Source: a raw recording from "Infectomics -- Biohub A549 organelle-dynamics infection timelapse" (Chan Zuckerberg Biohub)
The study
Live A549 human lung adenocarcinoma cells carrying a fluorescent organelle reporter and a viral-infection sensor are imaged in 3D over time on Mantis, a label-free and light-sheet microscope. With this marker, uninfected cells (9 fields, well A2) and Zika virus-infected cells (MOI 5; 9 fields, well B2) were filmed.

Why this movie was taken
It is one uninfected control field (no virus or vehicle) from a systematic collection on organelle dynamics during infection; it was not chosen for what it shows. Top panel: fluorescence, green = TOMM20 (mitochondria), magenta = mCherry infection sensor. From general knowledge, not the record, such sensors are anchored in the endoplasmic reticulum and move into the nucleus once the viral protease cuts them. Bottom panel: label-free phase of the same field, one plane. 55 frames, 30 min apart, 3 to 30 h after the plate's other wells were infected (taking the archive's time as the first frame); 0.186 µm per pixel. Fluorescence is a projection that may not span the cells' depth, shown with gamma 0.7 and fixed contrast; the brightest parts can saturate. Bleaching, drift and focus are uncorrected. Fields of one well may overlap.

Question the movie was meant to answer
Without virus, how do the cells, their mitochondria and the sensor signal look and behave over this period, as a comparison for infected wells?

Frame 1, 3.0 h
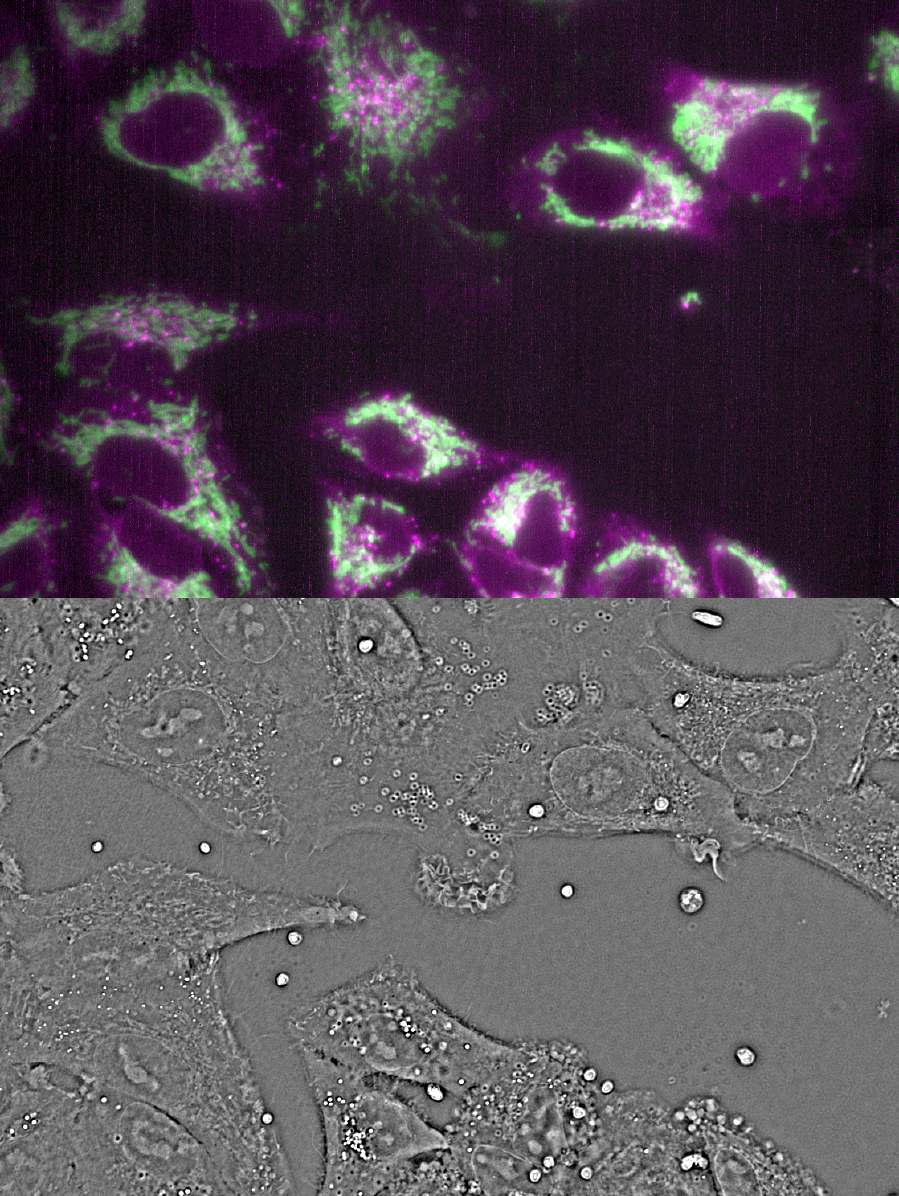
These A549 lung epithelial cells are alive, attached and uninfected, in a monolayer with open gaps that spread cells border with thin lamellae and one long tapered process. TOMM20 is a receptor of the outer mitochondrial membrane translocase, so its signal outlines the organelles that make ATP and, in other infections, relay antiviral signalling. Mitochondria normally ride microtubules and keep fusing and dividing. Here they pack around each nucleus as dense networks, thinning to separate short threads toward the periphery, with no general fragmentation or swelling.

The mCherry sensor should stay on the endoplasmic reticulum unless a viral protease frees it to enter the nucleus. With no virus, this field tests how stable that baseline is. The sensor forms a faint cytoplasmic haze plus bright puncta, often clustered beside the nucleus; these are probably lysosomes or autophagic bodies, where acid-resistant mCherry persists, although aggregates are possible. Nuclei already carry weak diffuse signal, clearest in the cell at the upper right, so some nuclear mCherry does not by itself mean infection; part of it may be sensor above or below the nucleus in the projection.

Phase shows smooth nuclear envelopes and prominent nucleoli, as expected of interphase cells. Expression and vesicle content vary, with the compact lower cluster richest in puncta and granules.

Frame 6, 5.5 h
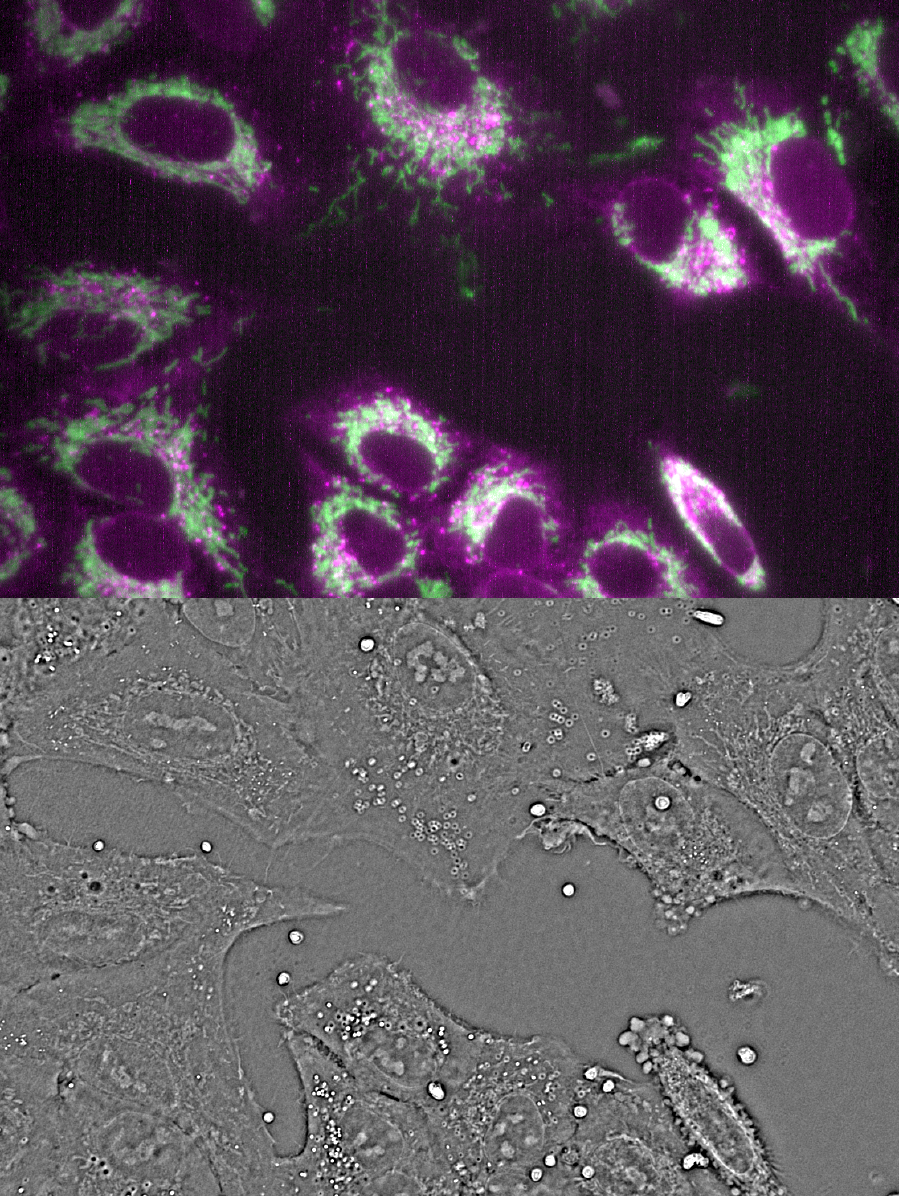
The cells are crawling and reshaping, and their mitochondria follow. The cell on the gap's upper right border draws in its long edge, blebs along it from about 4 to 5 h, then becomes a shorter polygon with ruffles. Its mitochondria shift from a ring around the nucleus to a pile on one side, probably as its microtubule array and nucleus reposition. Its upper right neighbour instead sends long tubules into a narrow extension, and the top central cell carries threads into a lobe advancing over the gap.

From the lower border, a spindle cell moves into the gap with blebs clustered at its front. Its intense TOMM20 and sensor signals probably reflect compact thickness; directed movement and an intact-looking nucleus argue against apoptosis.

Mitochondria remain tubular, and nuclear sensor signal shows no clear rise, so strong mitochondrial repositioning and blebbing occur here without virus.

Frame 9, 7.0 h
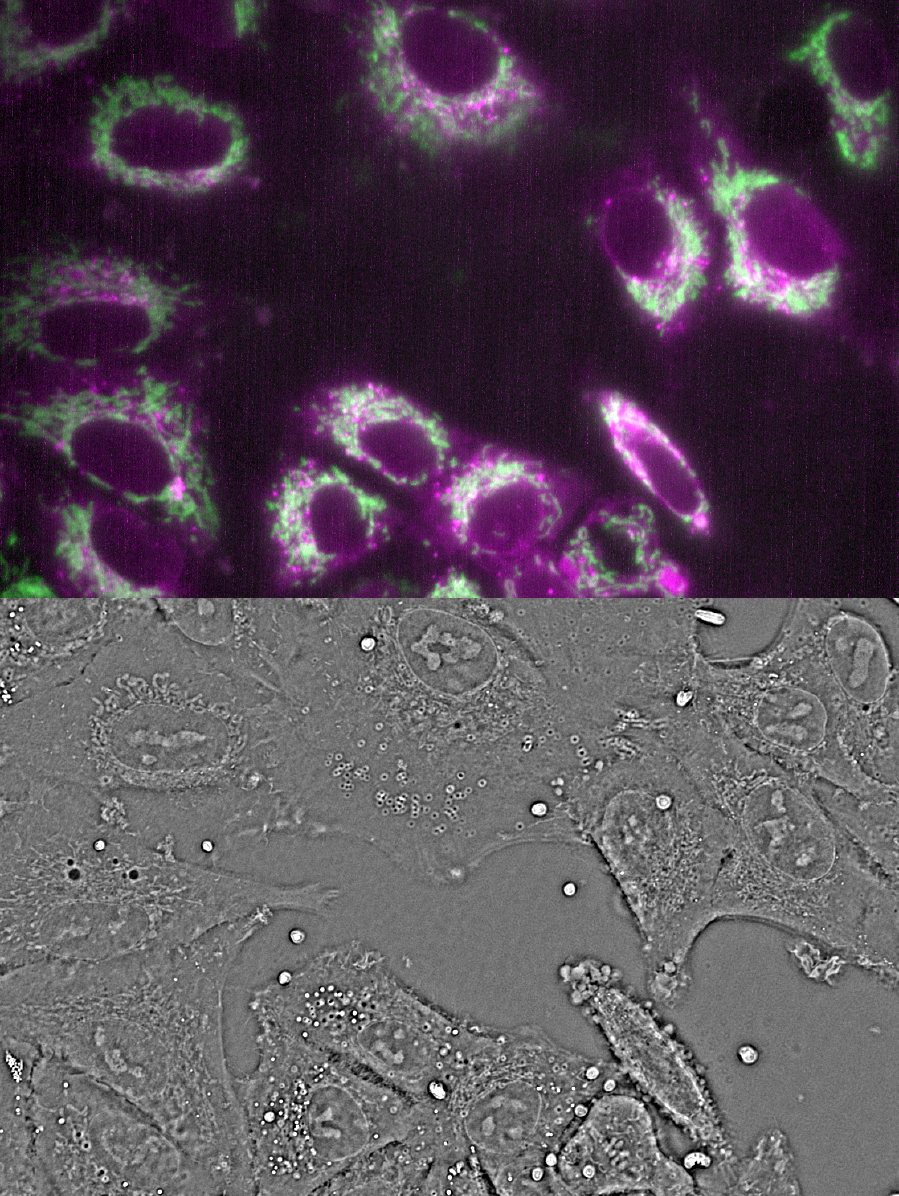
One cell in the lower cluster, just left of the spindle cell, is entering mitosis. At 6 h its mitochondria still cap a smooth nucleus; by 6.5 h the cell has drawn in and gained a refractile edge, and its nuclear outline is gone. By 7 h its mitochondria surround a central zone poor in both markers, where phase shows coarse, bar-like material, probably condensed chromosomes in prometaphase. Sensor is packed around that zone without a clear overall rise. This fits other human cells, where membranes, mainly endoplasmic reticulum, crowd outside a membrane-free spindle zone (PMC9066052), so the redistribution needs no protease.

Elsewhere, neighbours close the left arm of the gap as their lamellae meet, and the spindle cell keeps advancing. The upper left cell's mitochondria retract from its tapered ends into a compact ring, and long threads fade from the top central cell's lobe although its lamella persists; lost focus may contribute. The upper right cell's one-sided pile spreads into a crescent, showing that such clustering is reversible. Interphase nuclei still show no clear sensor rise.

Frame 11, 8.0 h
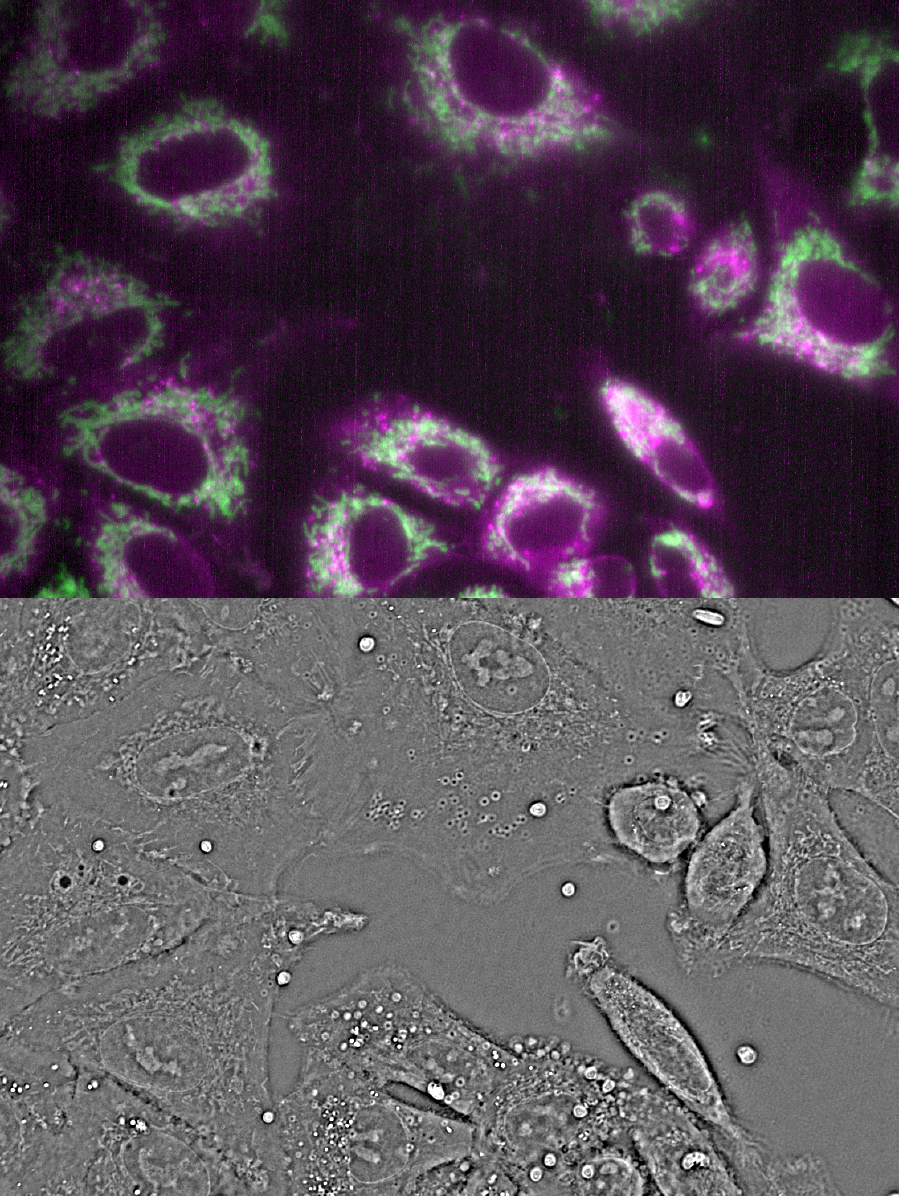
Two cells divide in this interval, so the uninfected population is proliferating. The mitotic cell in the lower cluster has split into two neighbouring daughters by 7.5 h, supporting the earlier prometaphase reading. The cell on the gap's upper right border, still flat at 7 h, is rounded by 7.5 h, with fine retraction fibres probably holding its old attachment sites. Its mitochondria spread around a zone they do not enter, probably the spindle and chromosomes, and by 8 h two compact daughters each carry TOMM20-labelled mitochondria and sensor puncta. Cytoskeletal dispersal of mitochondria through the mitotic cytoplasm would give both daughters a share.

One lower daughter now shows diffuse sensor in a round area, probably its re-formed nucleus, with a brighter rim. Sensor trapped at envelope reassembly, or lying above or below, could explain this without protease. Interphase nuclei show no clear rise.

The spindle cell advances with fewer front blebs, its mitochondria gathered ahead of a rearward nucleus, an arrangement common in migrating cells.

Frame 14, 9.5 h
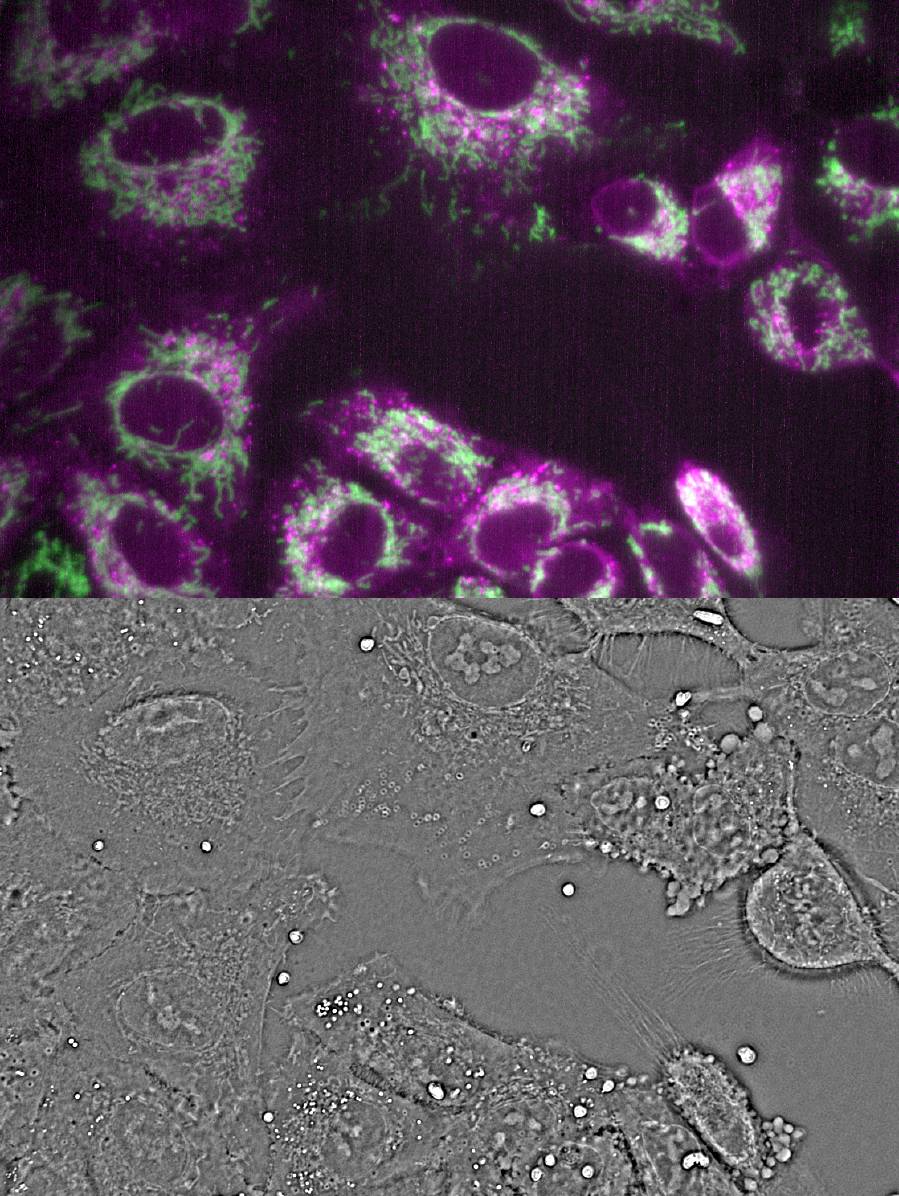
The two daughters by the gap's upper right border leave mitosis while their right-hand neighbour probably enters it. The daughters bleb vigorously at 8.5 to 9 h as they respread, and by 9.5 h each has a round nucleus with its mitochondria piled on one side. Faint sensor fills both nuclei and rims them, like the earlier lower daughter, but is only about as strong as it was in their mother's nucleus. Division therefore seems to restore the cell's own nuclear baseline rather than raise it. The neighbour, still flat at 9 h, rounds within 30 min onto retraction fibres; its nuclear outline is gone and its mitochondria ring a central zone.

The spindle cell stretches until 9 h, then its front recoils toward the lower cluster, trailing fibres over its lost ground. Tension probably broke its front adhesions; blebs at its opposite end may mean reversing polarity. Its rear sensor body looks hollow at 9 h, favouring a vesicle over a solid aggregate.

The top central cell's lobe regains long mitochondrial threads, though sharper focus may contribute.

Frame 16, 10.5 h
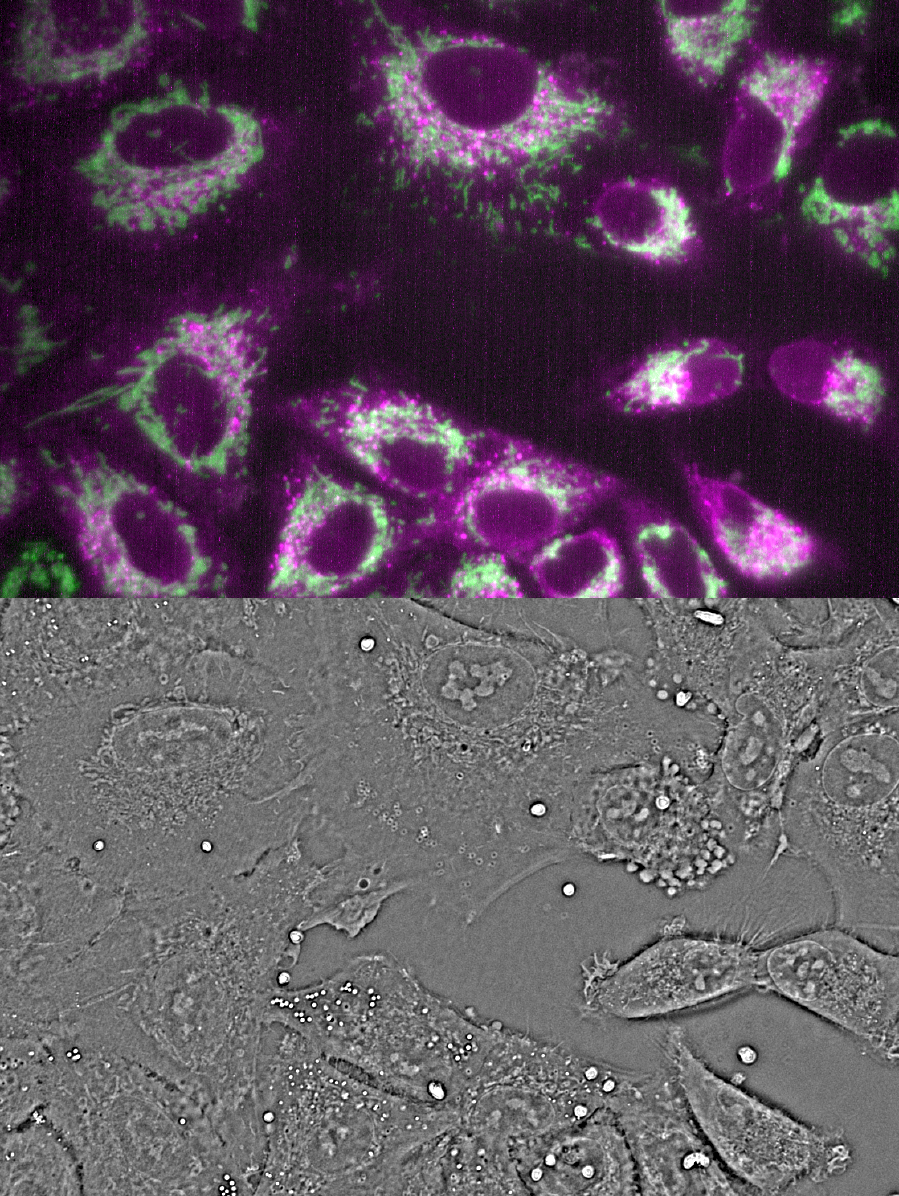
The right-hand neighbour completes division, confirming that it had entered mitosis: by 10 h it is two elongated daughters with mitochondria around re-formed nuclei, and by 10.5 h their nuclei face each other across a narrow junction, possibly the last cytoplasmic bridge. Mitochondria and sensor puncta have moved to the far side of each nucleus, probably gathered by microtubules around the centrosome. Diffuse sensor fills both new nuclei, at or up to about a third above the level in their mother's nucleus, which was already bright for this field, so daughters largely inherit the mother's baseline.

The older daughters differ: one still blebs about 2.5 h after separating, while its sister flattens, moves away and stretches mitochondria beside its nucleus.

The recoiled spindle cell reverses, as suspected. Its nucleus lies at the old front by 10 h, mitochondria gather at the opposite end, and it then spreads that way with a ruffling tip.

A small piece carrying both markers appears beside the top central cell's lobe, perhaps a shed, still-motile fragment. The lower left cell sends parallel mitochondrial tubules into a thin extension.

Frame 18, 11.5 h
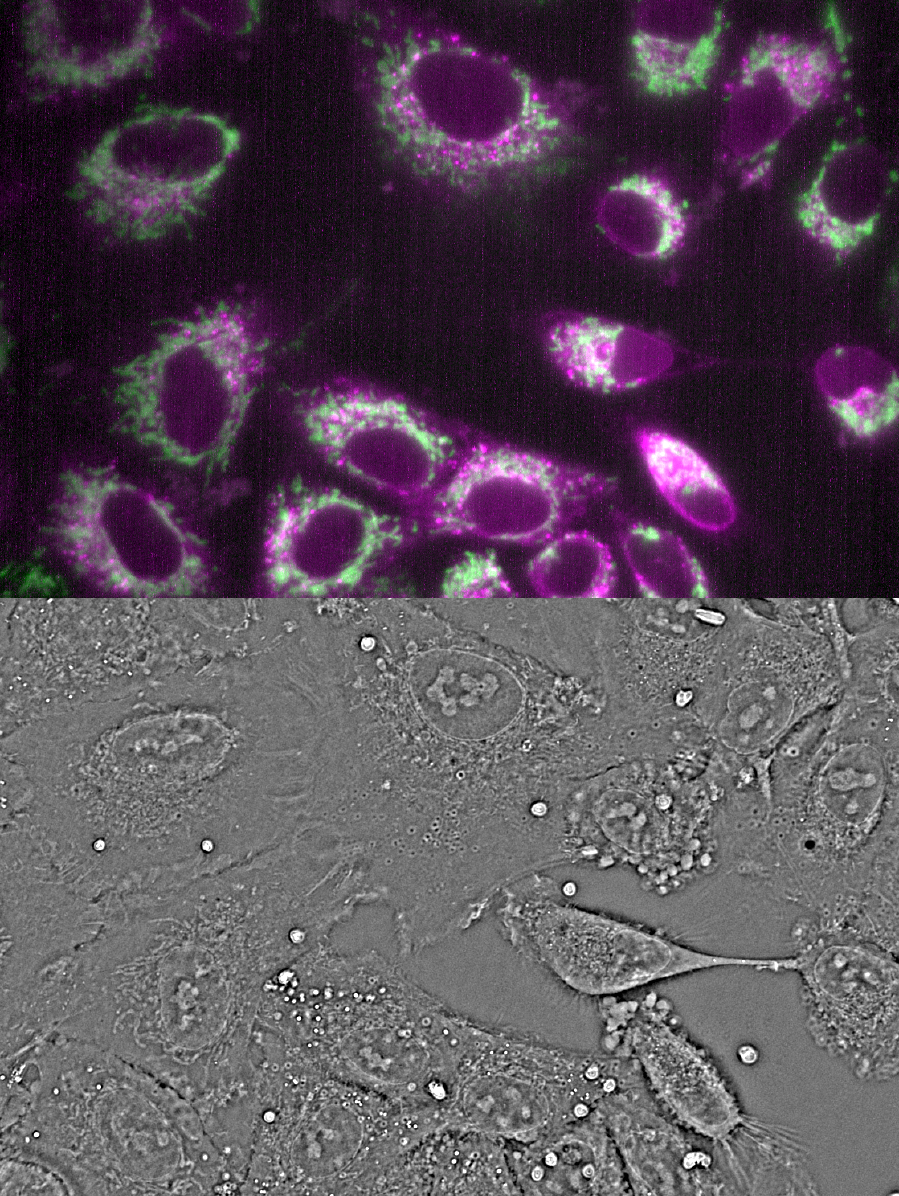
The latest sister cells crawl apart without visibly finishing abscission. Their short junction has drawn out into a thread roughly 20 µm long by 11.5 h, with faint sensor but no detectable TOMM20, so it is probably an intercellular bridge, although a stretched tail is possible. The left daughter advances with mitochondria ahead of its nucleus, while the right one flattens and shifts its mitochondria to the nucleus's lower side. Both nuclei hold steady diffuse sensor, the left about a third brighter than their mother's nucleus and the right about equal to it, so this is probably the lineage's own baseline rather than a passing mitotic state.

The spindle cell reverses again. It narrows by 11 h with mitochondria alongside its nucleus; by 11.5 h they fill the end nearest the left daughter, where blebs cluster, and the nucleus sits opposite, trailing retraction fibres. Its brighter sensor probably reflects this compaction.

The older blebbing daughter spreads and quiets somewhat. The lower left cell withdraws its parallel mitochondrial tubules, and threads fade again from the top central lobe, partly through blur.

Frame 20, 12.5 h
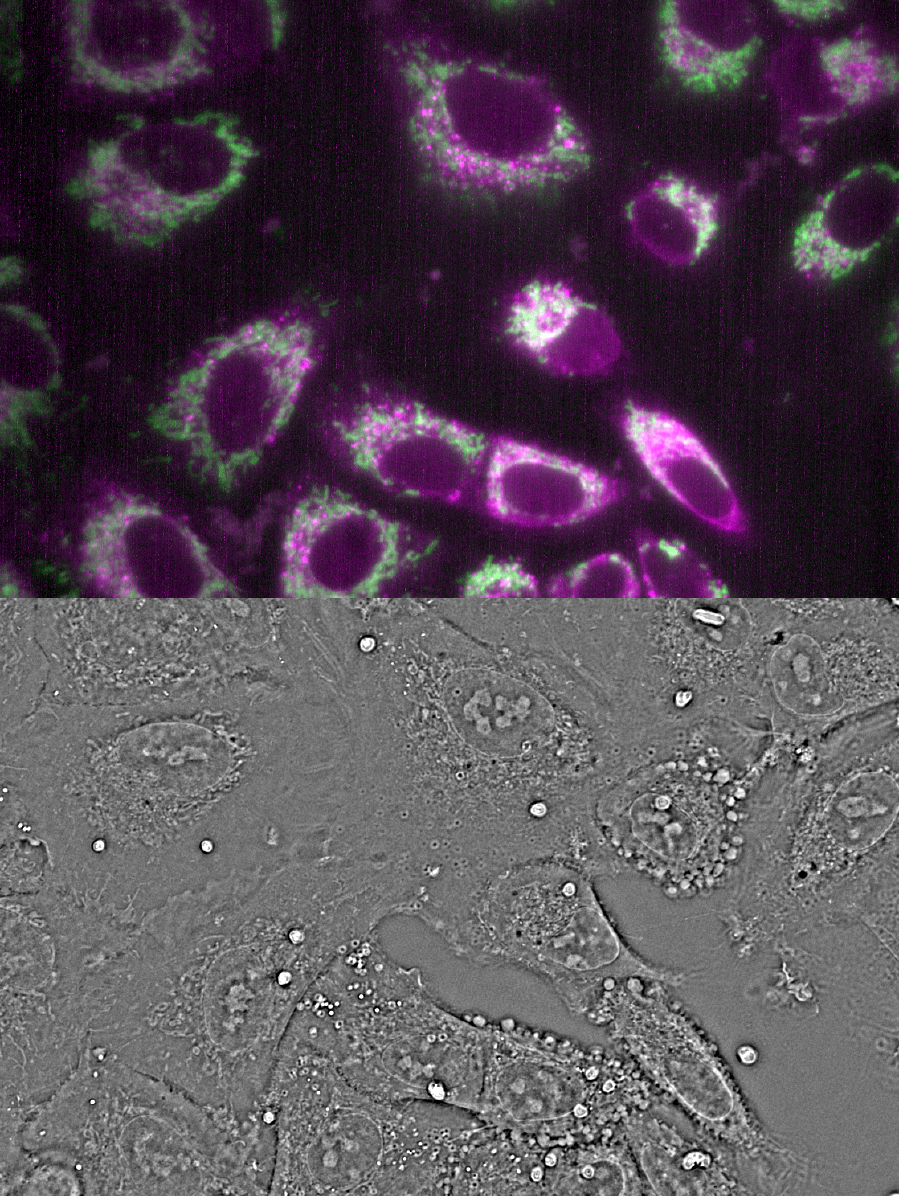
The thread between the latest sisters gives way by 12 h, leaving ragged material along its former path while the right sister crawls out of view. This material shrinks by 12.5 h and carries little of either marker, so it is probably membrane torn off as the connection broke, although I cannot tell a late abscission from a snapped tail. Freed of that tension, the left sister shortens into a block, then flattens and joins the sheet. Its mitochondria encircle a sensor-rich spot beside the nucleus, probably near the centrosome, and its nucleus still holds diffuse sensor about 2.5 h after division.

The spindle cell stretches until it meets this sister end to end, keeping its mitochondria ahead of its nucleus; its rear fibres are largely gone. Beside it, a lower-cluster cell narrows, blebs along its gap edge and brightens in sensor as it compacts, but its nucleus remains intact, so mitosis is unproven.

The older daughter blebs strongly around its whole margin, so its earlier quieting was temporary.

